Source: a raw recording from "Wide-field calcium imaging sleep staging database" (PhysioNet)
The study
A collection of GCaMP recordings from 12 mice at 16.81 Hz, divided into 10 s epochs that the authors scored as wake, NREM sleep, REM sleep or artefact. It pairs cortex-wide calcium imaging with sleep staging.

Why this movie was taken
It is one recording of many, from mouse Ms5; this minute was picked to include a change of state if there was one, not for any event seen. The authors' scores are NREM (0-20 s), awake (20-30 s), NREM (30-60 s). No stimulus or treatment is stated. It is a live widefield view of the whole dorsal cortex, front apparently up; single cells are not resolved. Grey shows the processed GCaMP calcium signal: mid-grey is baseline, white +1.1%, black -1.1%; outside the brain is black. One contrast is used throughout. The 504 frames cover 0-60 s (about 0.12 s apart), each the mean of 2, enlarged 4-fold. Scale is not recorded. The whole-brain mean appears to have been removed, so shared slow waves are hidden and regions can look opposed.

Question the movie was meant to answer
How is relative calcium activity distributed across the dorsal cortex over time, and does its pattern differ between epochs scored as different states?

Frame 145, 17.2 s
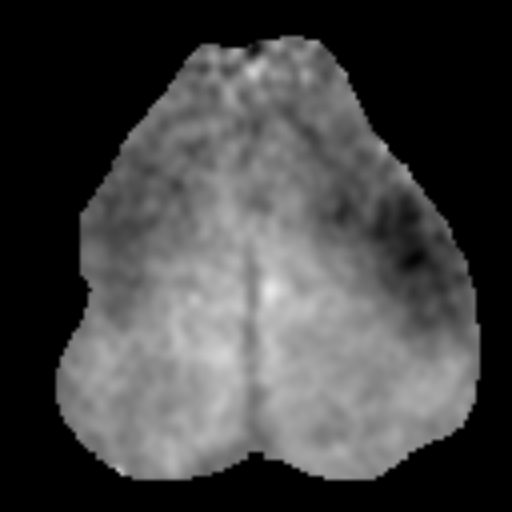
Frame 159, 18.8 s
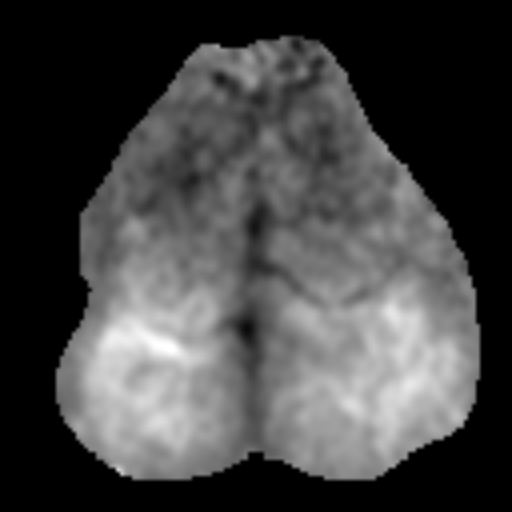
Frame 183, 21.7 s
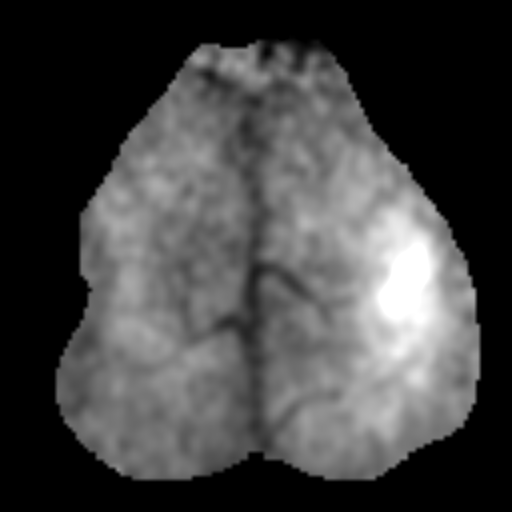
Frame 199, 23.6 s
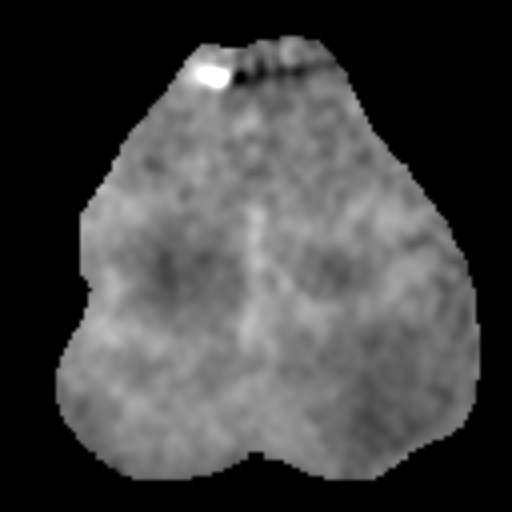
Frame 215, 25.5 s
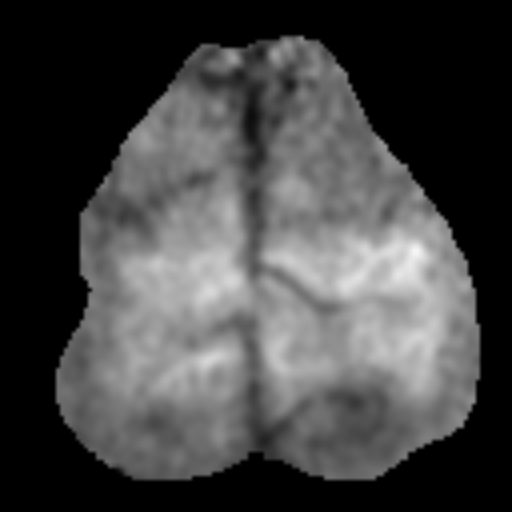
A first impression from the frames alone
A strong one-hemisphere activation of lateral somatosensory cortex begins in scored NREM, about a second before the scored wake block. Seen: the right lateral area climbs out of its own deep low at 17.2 s, passes baseline near 18.7 s, saturates the display at 20.5-22.2 s and is nearly gone by 23.6 s, while the left reaches only a modest level. Most other changes in this minute are roughly mirrored. Known: arousals from NREM can be local. Inference: this may be a partial, hemisphere-biased arousal, or sensory input from whisking or touch on the opposite side, that precedes or triggers the scored awakening. Mean removal can exaggerate the asymmetry but cannot create it.

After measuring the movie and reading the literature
Waking-time flare in right touch cortex, starting two-sided
Around one scored awakening, the touch area on the right side of a mouse's cortex stayed strongly active for about three seconds, but the rise began on both sides and became clearly one-sided only over the next second or so, so this single event does not show that one half of the brain woke first.

The deciding tests, EEG/EMG timing, face video, raw fluorescence and reflectance, cannot be run here, and this is one event in one mouse. What is seen is a strong calcium rise in right lateral cortex, probably somatosensory by position, from -0.66% at 17.3 s to 1.01% at 22.0 s, ended by 23.7 s. It is far above the 0.04% noise, with no repeated frames.

The claim that one hemisphere starts first is not supported. When the right passes baseline at about 18.8 s, mirrored strips are level: posterior 0.47 right and 0.53 left, middle 0.03 and 0.05. A right bias then grows in the middle and anterior strips from 19.3 s (0.44 against 0.22), about 0.7 s before the block edge, which counts partly for the first reader. The right also climbs further from a deeper low, and the early left focus lies further back than the later right core, so two waves may overlap. The difference leaves its usual range only at 19.9-20.8 s, depending on the left reference. Scores cover 10 s each, so a lead of one second over a block edge says nothing about a lead over waking.

Asymmetry is not special to this moment: the right zone falls 1.04% below the left at 30.6 s, and the main asymmetric pattern computed without the event matches it at r = 0.90. None of 5 other NREM-to-wake boundaries shows this right rise. However, Ms3_fc3 has a strong opposite asymmetry 2.3 s before its wake block, in a period with movement-like blotches; so large asymmetry of some kind falls near 2 of 6 boundaries, which keeps a partial arousal open at about 10%.

Processing contributes. Right-left follows the inverted sinus signal (r = -0.78), as expected if a shared signal was removed from regions of unequal gain. A related Culver-lab study regressed the global signal pixel by pixel (PMC5648115); if done here, this could itself create left-right differences. Gain alone predicts 0.14% where 0.48% is seen.

The preferred reading, inferred, is an ordinary arousal with movement: two-sided at first, then right-biased by left whisker or face input. Facial movement raises somatosensory calcium signal in awake mice (PMC9653484, the nearest opened paper), and local somatosensory arousals in NREM are known from electrical recording (PMC8291975). What is left as new is one right-biased persistence without a known cause. The source paper was not found.

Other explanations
1. Hemisphere-biased partial arousal that leads or triggers waking, about 10%. For: right bias in middle and anterior strips from 19.3 s; Ms3_fc3 also has a strong (opposite) asymmetry 2.3 s before a wake block. Against: level on both sides at 18.8 s; 10 s scores cannot order events within seconds; no similar right rise at 0 of 5 other boundaries.

2. Haemodynamic or global-signal-removal effect as main source, about 20%. For: right-left follows the sinus at r = -0.78 here, -0.48 to -0.59 in other Ms5 movies; dark vessels; related Culver-lab work regressed the global signal from each pixel (PMC5648115). Regression with unequal weights can create a left-right difference, so 'mean removal cannot create it' holds only for plain subtraction. Which was used here is unknown. Against: similar sinus dips at 4.4 and 19.1 s give right-left -0.01 and 0.08, versus 0.58 at 22.0 s.

3. Recurring asymmetric mode of this animal or window, unrelated to arousal, about 12%. For: leading antisymmetric component without the event correlates 0.90 with the event map; opposite sign at 26.7, 30.8, 56.4 s. Against: the largest positive excursion falls at the scored wake block; no broad right-left difference as large elsewhere in this movie, though the -1.04% hot-zone swing at 30.6 s comes close.

4. Motion, saturation or frame fault, about 3%. Against: smooth 3-4 s course, no high-frequency burst, distinct frames. Frontal blotches suggest some movement; no raw image for a registration test. Averaging of 2 frames and the one-minute excerpt cannot create it; display clipping only lowers the peak. Single widefield projection: depth and vessels above cortex are mixed in.

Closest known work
Nearest opened: PMC9653484 (passages): cortex-wide GCaMP imaging over sleep and wake; facial movements go with raised somatosensory and motor signal in wake; main components generally symmetric. Same: method, region, movement link. Left as new: one unexplained right-biased persistence at one scored awakening.
PMC8291975 (opened, passages): local cortical arousals in mouse hindlimb S1 in NREM, more frequent after nerve injury, seen by LFP with heart-rate rise. Same: local S1 arousal. Differs: electrically verified, hindlimb, continuing NREM; not calcium.
PMC7758068 (opened, passages): bilateral neural and blood-volume correlation highest in NREM, lowest awake; asymmetry is more expected in wake.
PMC5648115 (opened, passages): mouse GCaMP imaging with global-signal regression from every pixel; supports the processing rival.
PMC9426778 (opened, passages): asymmetric whisker positioning in head-fixed mice, in a maze task; behavioural only.
PMC6342525 (abstract only): local NREM in mouse sensory cortex.
PMC12459234 (abstract only): gradients on awakening in human EEG.

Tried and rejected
Exact mirror ROI alone: it misses the left activity, which lies slightly lower; supplemented by a best-correlated left homologue, whole lateral regions and matched strips. An earlier draft dated one-sidedness only to 19.9 s or later; matched strips show a right bias from 19.3 s, so that was corrected. Repeated or spliced frames: none. Noise burst: not seen. Gain-times-global as sole cause: under-predicts the event. Repeat at other awakenings: no right rise at 5 boundaries, one opposite asymmetry in Ms3. Ms2 and Ms3 are weak tests: low homotopic correlation (0.46, 0.25), artefacts, no registration.

